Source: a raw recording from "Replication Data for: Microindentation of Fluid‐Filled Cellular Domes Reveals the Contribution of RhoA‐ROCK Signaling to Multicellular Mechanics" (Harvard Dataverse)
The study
The authors indent fluid-filled domes, places where a cultured cell monolayer lifts off the dish, with a micro-tensiometer to test the role of RhoA-ROCK signalling in multicellular mechanics. Cell type and species are not stated; a lab sheet suggests iPSC-derived choroid-plexus-like epithelium (inferred).

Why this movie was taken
It belongs to a permeability assay with 4 kDa dextran, in which nine fields were each recorded twice at '0hr' and twice at '2hr' of Rho activation, with no untreated time-matched control. This is field 7, first baseline recording, before Rho activation. Live monolayer, top view. Grey is 488 nm-excited fluorescence, inferred to be dextran; darker areas then have less dye in the optical section. No cell label is recorded, domes are not annotated, and bright specks are unidentified. Single confocal plane, 4x/0.2 NA, 3.04 µm/pixel, field 3.1 mm wide; 8 frames, 78 s apart, 0 to 546 s. Dextran addition time is not recorded, and no stimulus is recorded during the movie. Contrast is fixed within the movie, with the brightest specks clipped; brightness cannot be compared between movies. It may be uneventful.

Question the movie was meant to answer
Before Rho activation, how is the dextran signal distributed over this field, and does it change over about 9 min?

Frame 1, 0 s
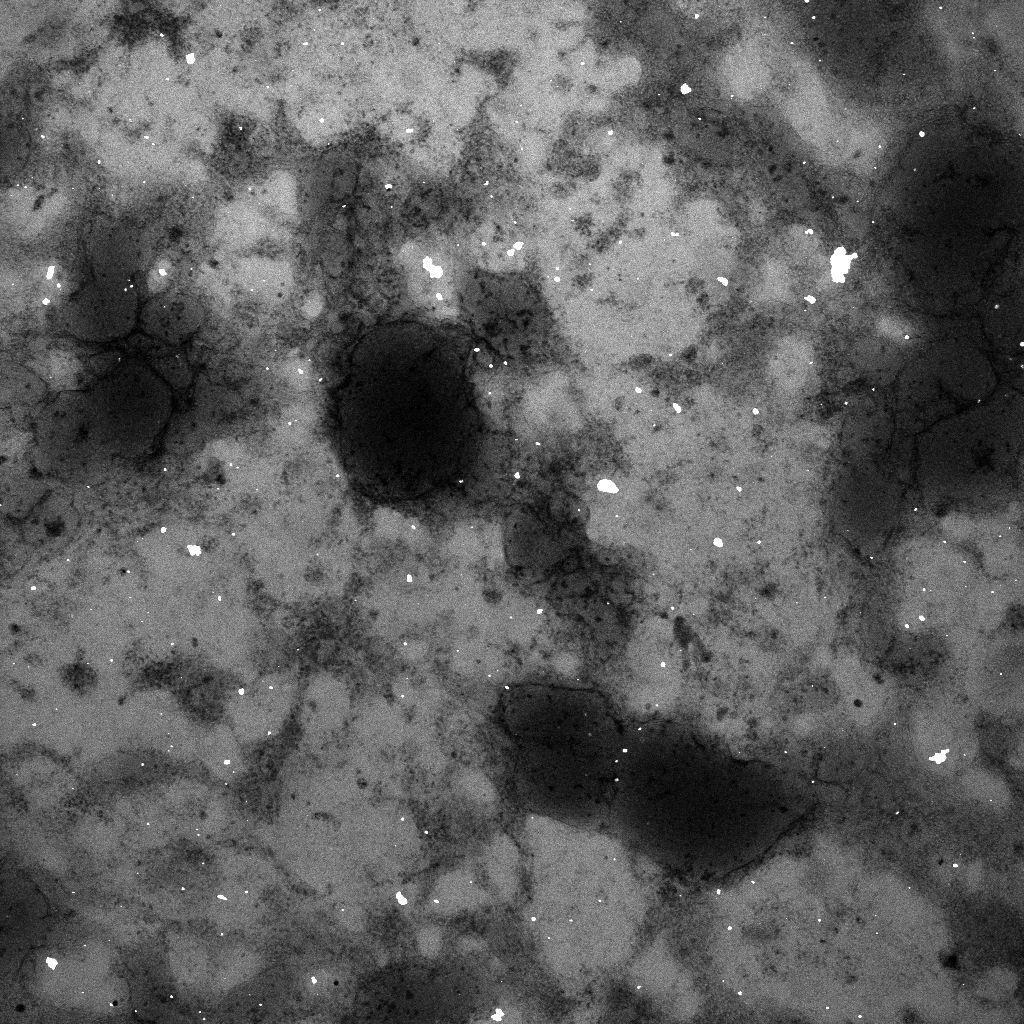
This is a living epithelial sheet, possibly choroid-plexus-like, whose barrier is being tested with 4 kDa dextran, a tracer small enough to slip slowly between cells. In fluid-transporting epithelia generally, tight junctions seal the gaps between cells while ion pumps draw water across the sheet. Fluid trapped beneath it lifts patches off the dish as domes, so a dome needs both active transport and a reasonably tight seal. RhoA, through ROCK, drives actomyosin contraction, which tensions the sheet and can loosen junctions; the experiment will later activate Rho and ask whether dextran passes more easily. This is the baseline.

The dye is already unevenly distributed. Broad areas carry dextran signal, while several rounded territories contain much less; the best-defined one measures about 0.5 by 0.6 mm and so spans many cells. These are probably domes whose fluid excludes the tracer, if the dye was added above the sheet. Thin, dye-poor lines rim and branch between them, perhaps folds or cell ridges where the sheet bends or stays attached. Thick cell mounds, or a sheet crossing the thick low-magnification optical section at different heights, could also look dark. The mottled areas may be cells displacing dye. One frame shows where dextran is, not how fast it leaks.

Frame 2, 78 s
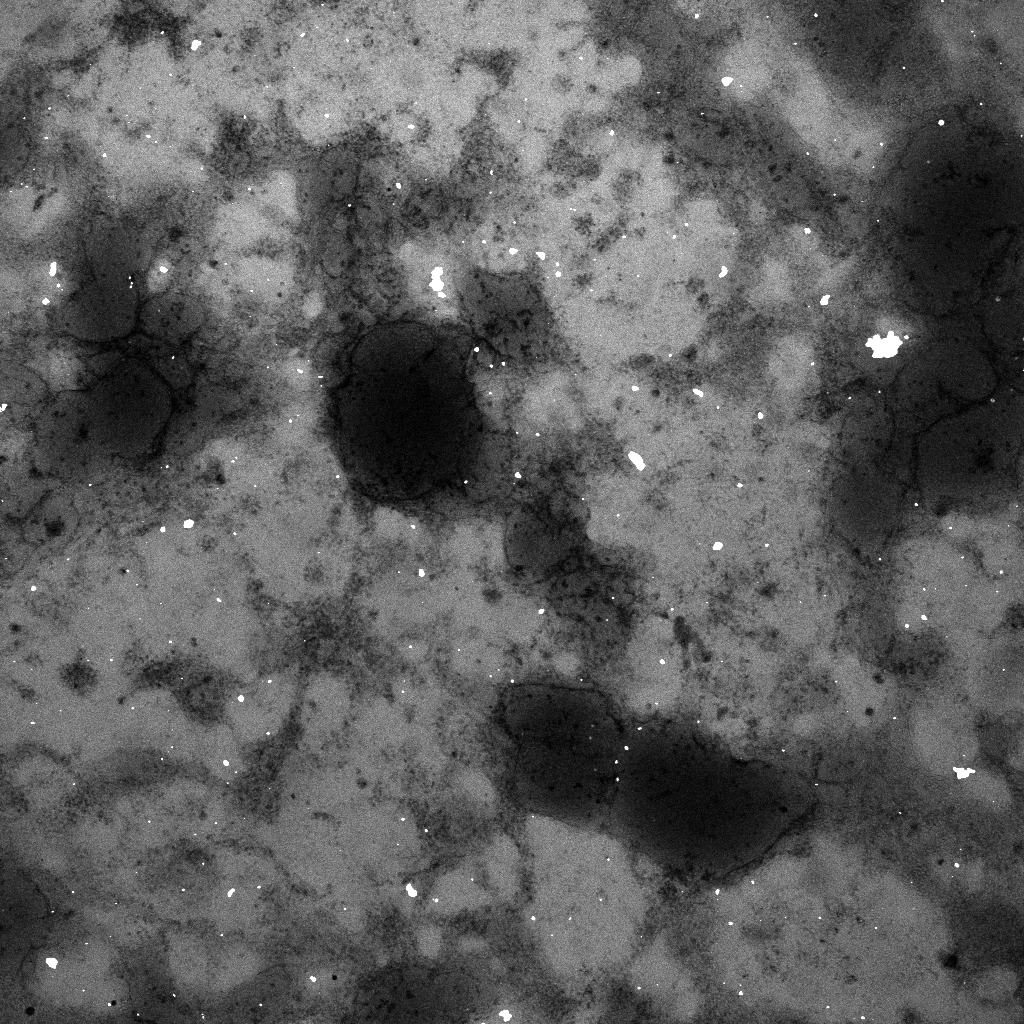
The epithelial sheet holds its dextran pattern while loose material drifts, probably in the medium above it. The largest bright cluster travels about 0.28 mm and turns, averaging 3 to 4 µm/s, far faster than epithelial cells crawl. Other clusters move shorter distances in different directions, so the fluid is probably circulating unevenly. Some specks stay put, perhaps stuck to cells. The drifters could be dye aggregates, debris or shed dead cells; they do not report transport through the sheet.

The rounded dye-poor territories and their branching rims keep their positions and outlines, with no clear filling or collapse. Free 4 kDa dextran should diffuse on the order of 100 to 150 µm in 78 s, so such broad contrasts should blur in open fluid, especially if it is stirred. Something fixed must maintain them: a sealed dome is one candidate, but thick cell mounds displacing dye would also persist. Slow leakage through junctions remains possible.

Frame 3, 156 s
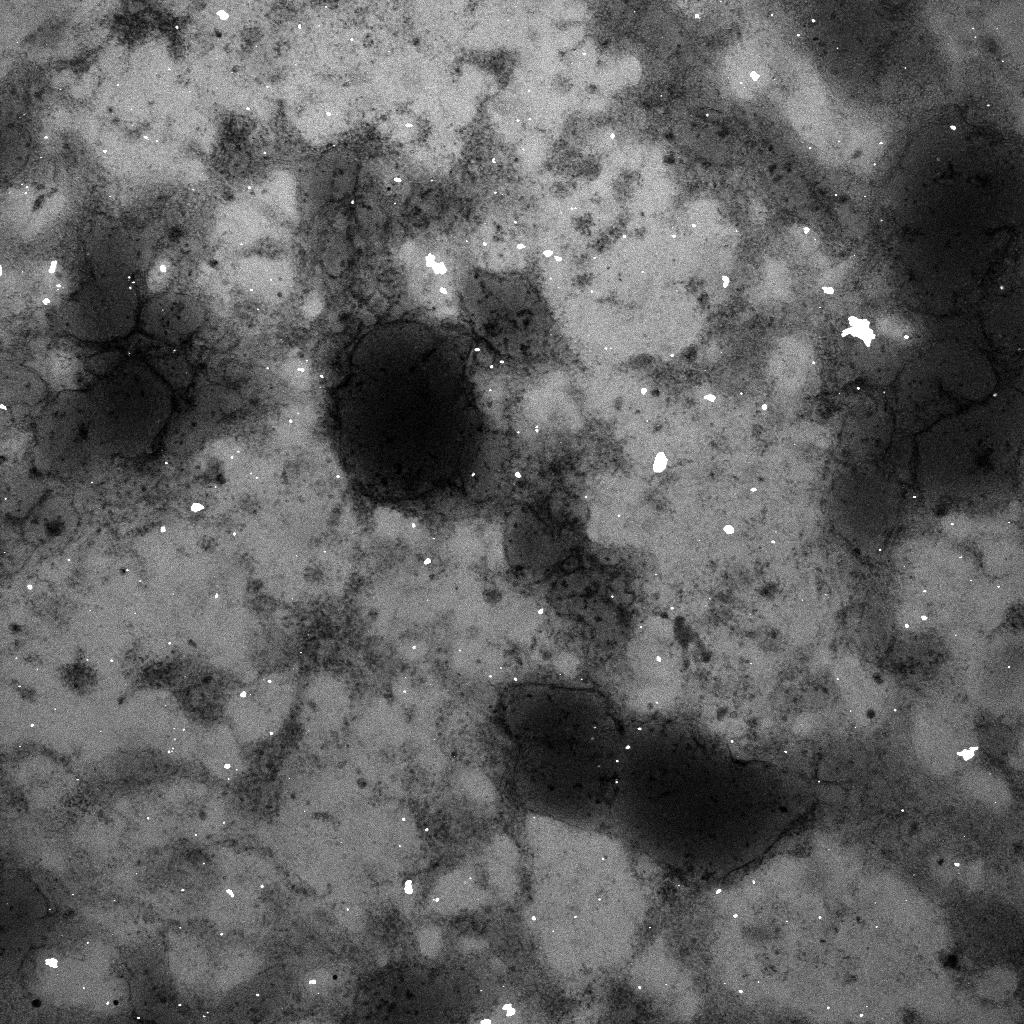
The sheet keeps its dye-poor territories for another 78 s, with no visible filling, collapse or spread of dextran across their rims. The signal does rise by about 3%, or 3 to 4 grey levels, over the dye-rich areas and by about 1 level inside the dye-poor ones. A step this widespread more likely comes from illumination, focus or dye in the medium than from dextran crossing the rims, so any leakage or dome volume change is still too slow or too small to see here.

The fluid carrying the loose material still moves, but the largest cluster has slowed to about 1 µm/s, covering roughly 90 µm. Many other clusters drift 60 to 120 µm, mostly in a shared direction that differs from its path, so the flow is uneven. By moving off, the cluster uncovers a small dye-rich patch that was already there at 0 s. This patch is probably a low spot or gap between raised areas of the sheet, not dye shed by the cluster.

Small specks stay lined up along the border between the two adjoining dark territories. They may have settled in a furrow between raised domes, which would fit a sheet lifted on both sides, though cell mounds could form the same valley.

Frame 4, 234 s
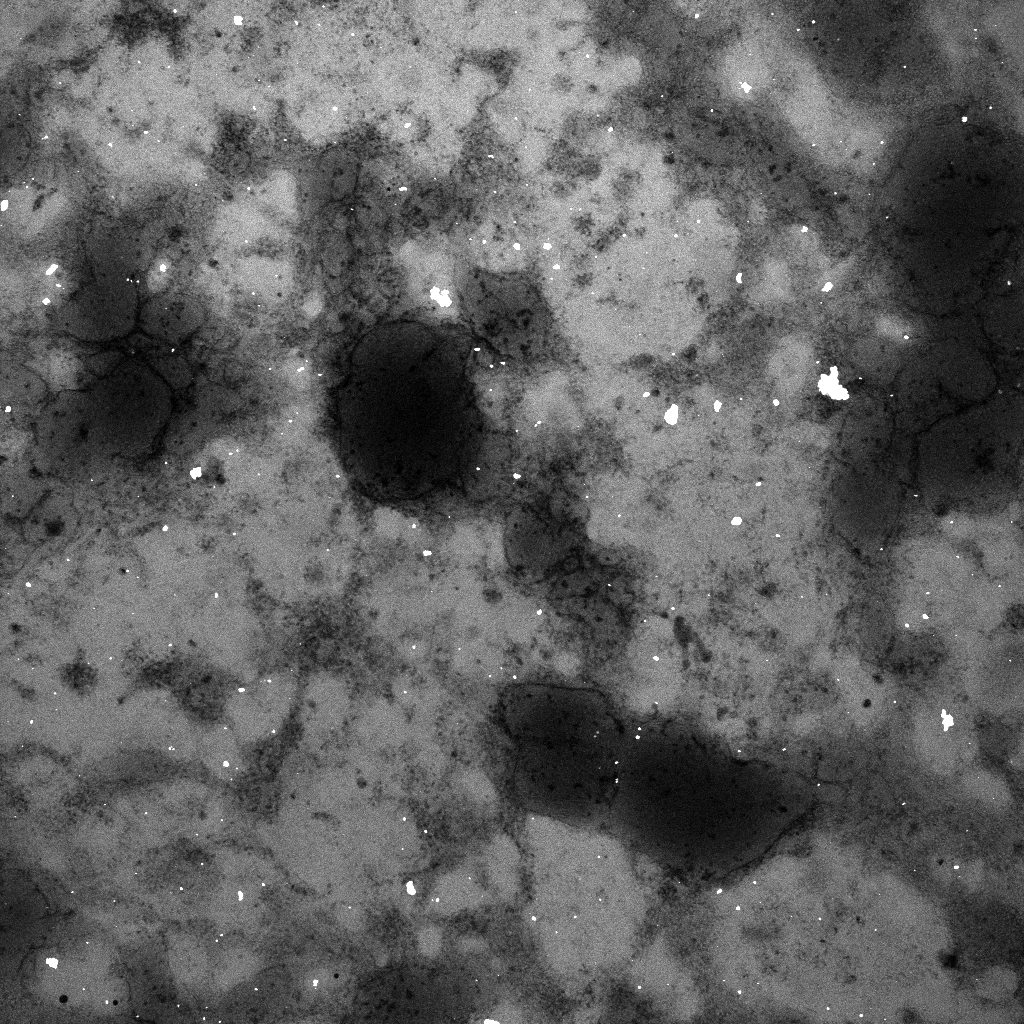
The epithelial sheet still maintains its dextran pattern: the rounded dye-poor territories keep their edges and branching rims, with no visible leak, collapse or dome growth. Over these 234 s, free 4 kDa dextran should spread roughly 250 µm, close to the radius of the best-defined territory. The persistence therefore strengthens the case for a barrier or displacing cells, without telling domes from mounds.

Loose material shows that the fluid is still moving unevenly. The largest cluster speeds up again, to about 2.4 µm/s (190 µm), and changes orientation, as a freely suspended particle would. A nearby cluster travels about 150 µm the opposite way, a few others cover 100 to 120 µm, and many shift only 30 to 40 µm, perhaps because they lie in slower fluid. Despite this stirring, the small dye-rich patch near the largest cluster's former position remains, supporting a fixed low spot or gap in the sheet. Along the border between the two adjoining territories, two specks hold their places, probably stuck there, but the largest slips about 40 µm along it. That one is loose, resting on the sheet or drifting just above it.

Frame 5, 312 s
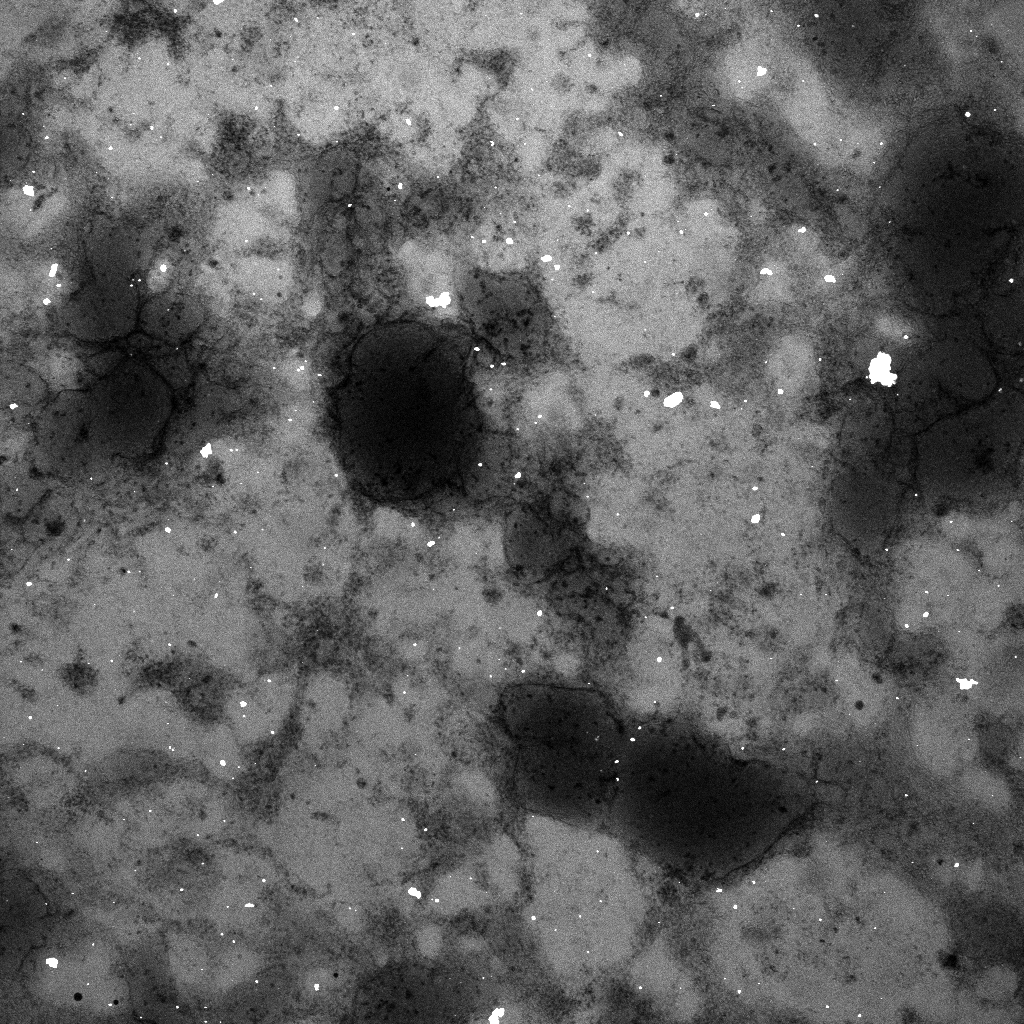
The epithelial sheet keeps dextran distributed as before: the dye-poor territories show no visible filling, shrinkage or swelling, and their rims stay in place. Five minutes of stability before Rho activation points to a steady structure, though leakage could be too slow to see, or already balanced.

The surrounding fluid carries the largest cluster about 150 µm, roughly 2 µm/s, onto the edge of a dye-poor territory. Some fluid therefore probably overlies this edge, but one frame every 78 s cannot show whether the cluster slowed or touched the sheet on the way. A low dome, or a mound filling only part of the thick optical section, would both allow this. Its departure uncovers part of a dye-poor branch that was visible before the cluster arrived, so the branch is probably a fold or ridge of the sheet.

Many other clusters drift 40 to 130 µm in a broadly similar direction, so the flow is more coordinated now. Two specks on the border between the adjoining territories remain in place, consistent with attachment, while the larger one that slipped earlier shifts another 15 µm or so.

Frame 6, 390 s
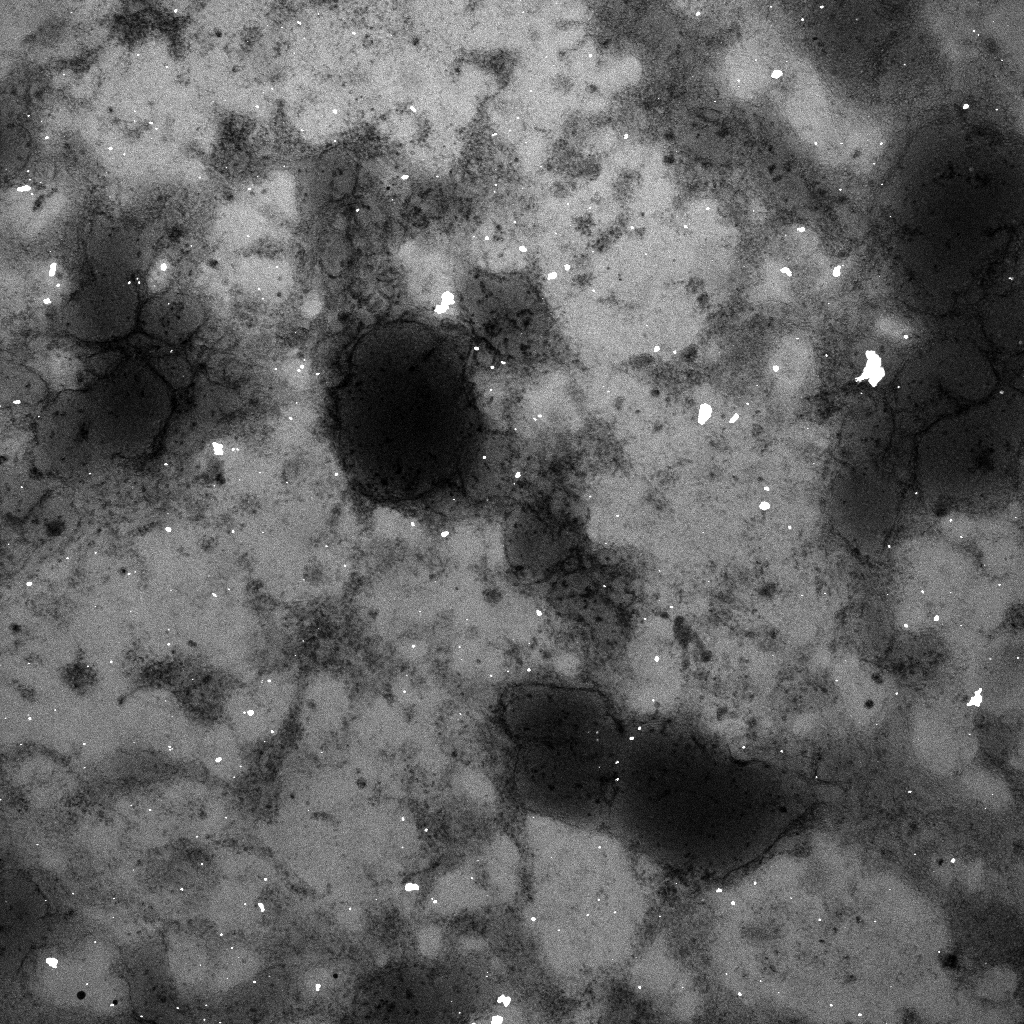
The epithelial sheet keeps its dextran distribution at six and a half minutes: the dye-poor territories neither fill, shrink nor swell visibly, and their branching rims hold position. Before Rho activation, any junctional leak or net fluid pumping therefore remains below what this view can detect.

The largest cluster slows sharply at the edge of the dye-poor territory, shifting about 30 µm (0.4 µm/s) back toward the dye-rich side while its silhouette changes. It is probably turning, so it is not firmly stuck, but it may be in slow fluid or brushing a raised part of the sheet.

The medium has not stopped moving: another cluster out over the dye-rich area travels about 100 µm and rotates, while many others drift 35 to 70 µm. The specks between the two adjoining territories all hold position over this interval, including the one that had been moving, so it may have settled for now.

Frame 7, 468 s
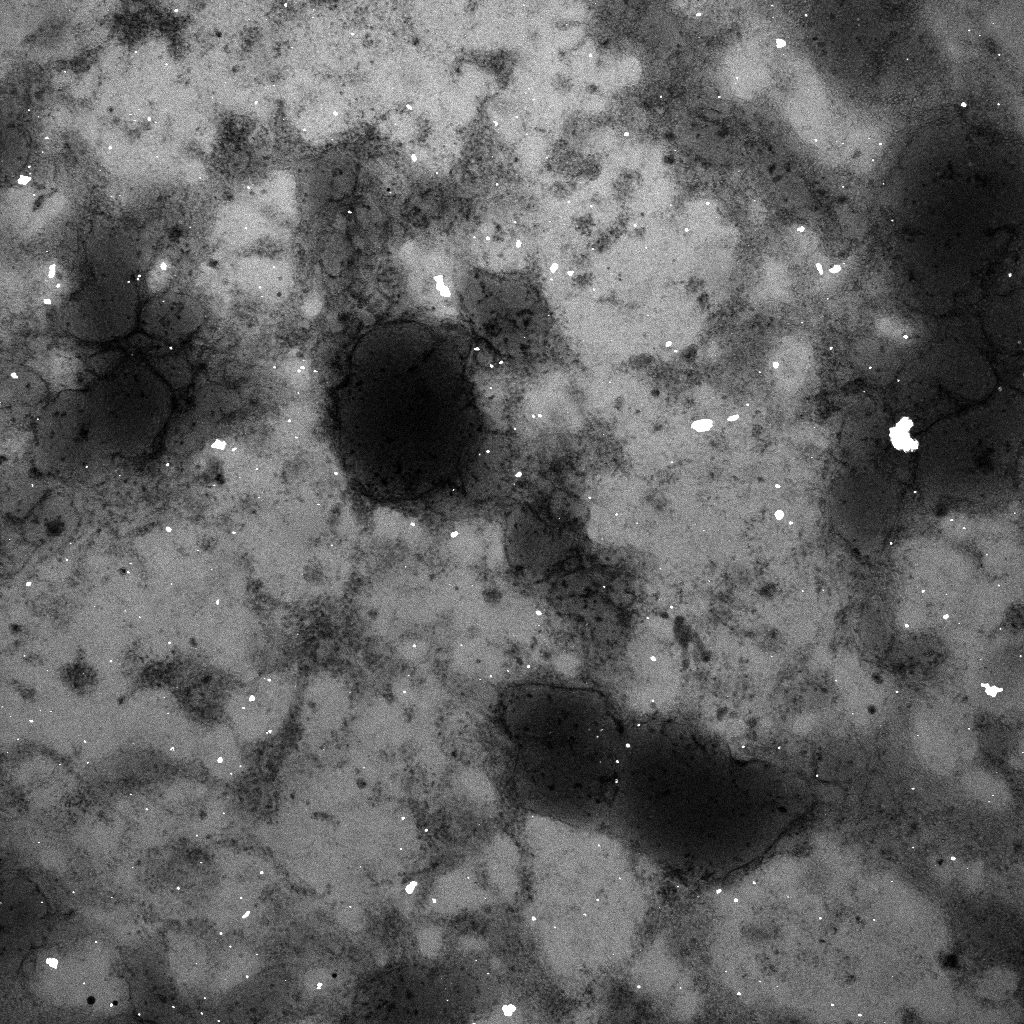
The epithelial sheet still maintains its dextran pattern: the dye-poor territories neither fill nor change outline visibly, so any baseline leak or net pumping remains undetectable over nearly eight minutes.

Fluid carries the largest cluster about 220 µm (2.9 µm/s), its fastest travel since the first interval, further into the dye-poor region, where it now covers a junction of the branching rims. The rims beyond it look undisturbed. There is probably open fluid above at least this part of the region, and the pause at its edge was temporary. That still doesn't separate a low dome from a partial-height mound.

Flow stays uneven: one smaller cluster travels about 100 µm toward a neighbour that mainly rotates in place, while others shift 35 to 55 µm. Near one edge of the field, a small, round, dye-free body drifts about 35 µm, continuing a steady course, while a smaller one close by stays fixed. The drifter could be a shed cell that excludes dextran, or a bubble; the fixed one may be attached. On the border between the adjoining territories two specks remain in place, and the loose one moves about 25 µm along it.

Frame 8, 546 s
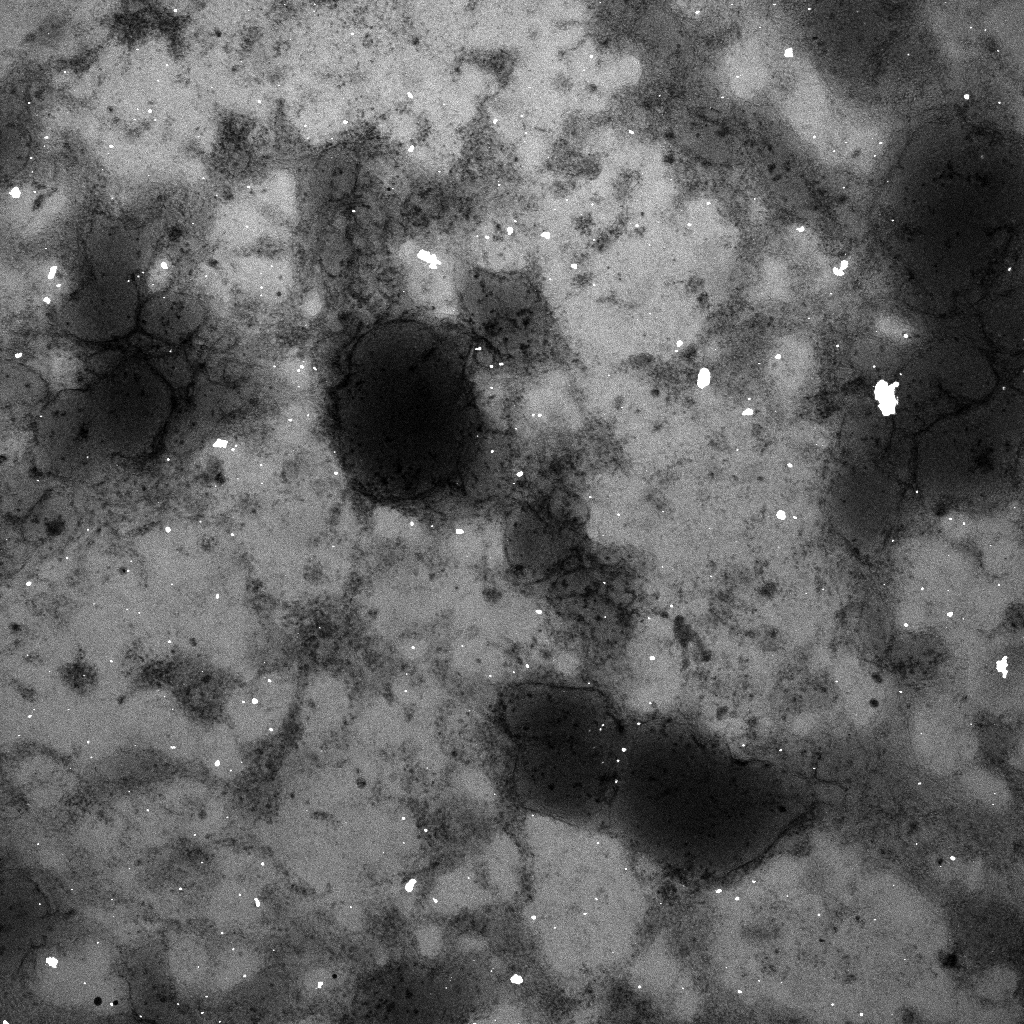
The epithelial sheet ends this baseline with its dextran pattern intact: the dye-poor territories show no visible filling, collapse or swelling. Over 546 s, free 4 kDa dextran should spread about 380 µm, more than the 250 to 300 µm radius of the best-defined territory, so persistent barriers or dye-displacing cells must maintain the contrast. The edges of that territory have not moved measurably since 0 s. The whole field is about 4 to 5% brighter than at the start, but dye-rich and dye-poor areas rose together, so this is not selective filling. Any leakage or net pumping remains below detection, and domes still can't be told from mounds.

Fluid carries the largest cluster about 130 µm (1.6 µm/s), partly back toward the dye-rich area, uncovering the rim junction with its branches intact. That supports a pre-existing fold or ridge and passage above it without lasting attachment. Another large cluster travels about 140 µm and turns roughly a quarter circle. The two clusters that were closing in now touch, perhaps aggregating or lying at different heights. On the border between the adjoining territories two specks have held throughout, while the loose one is back within a few micrometres of where it began.

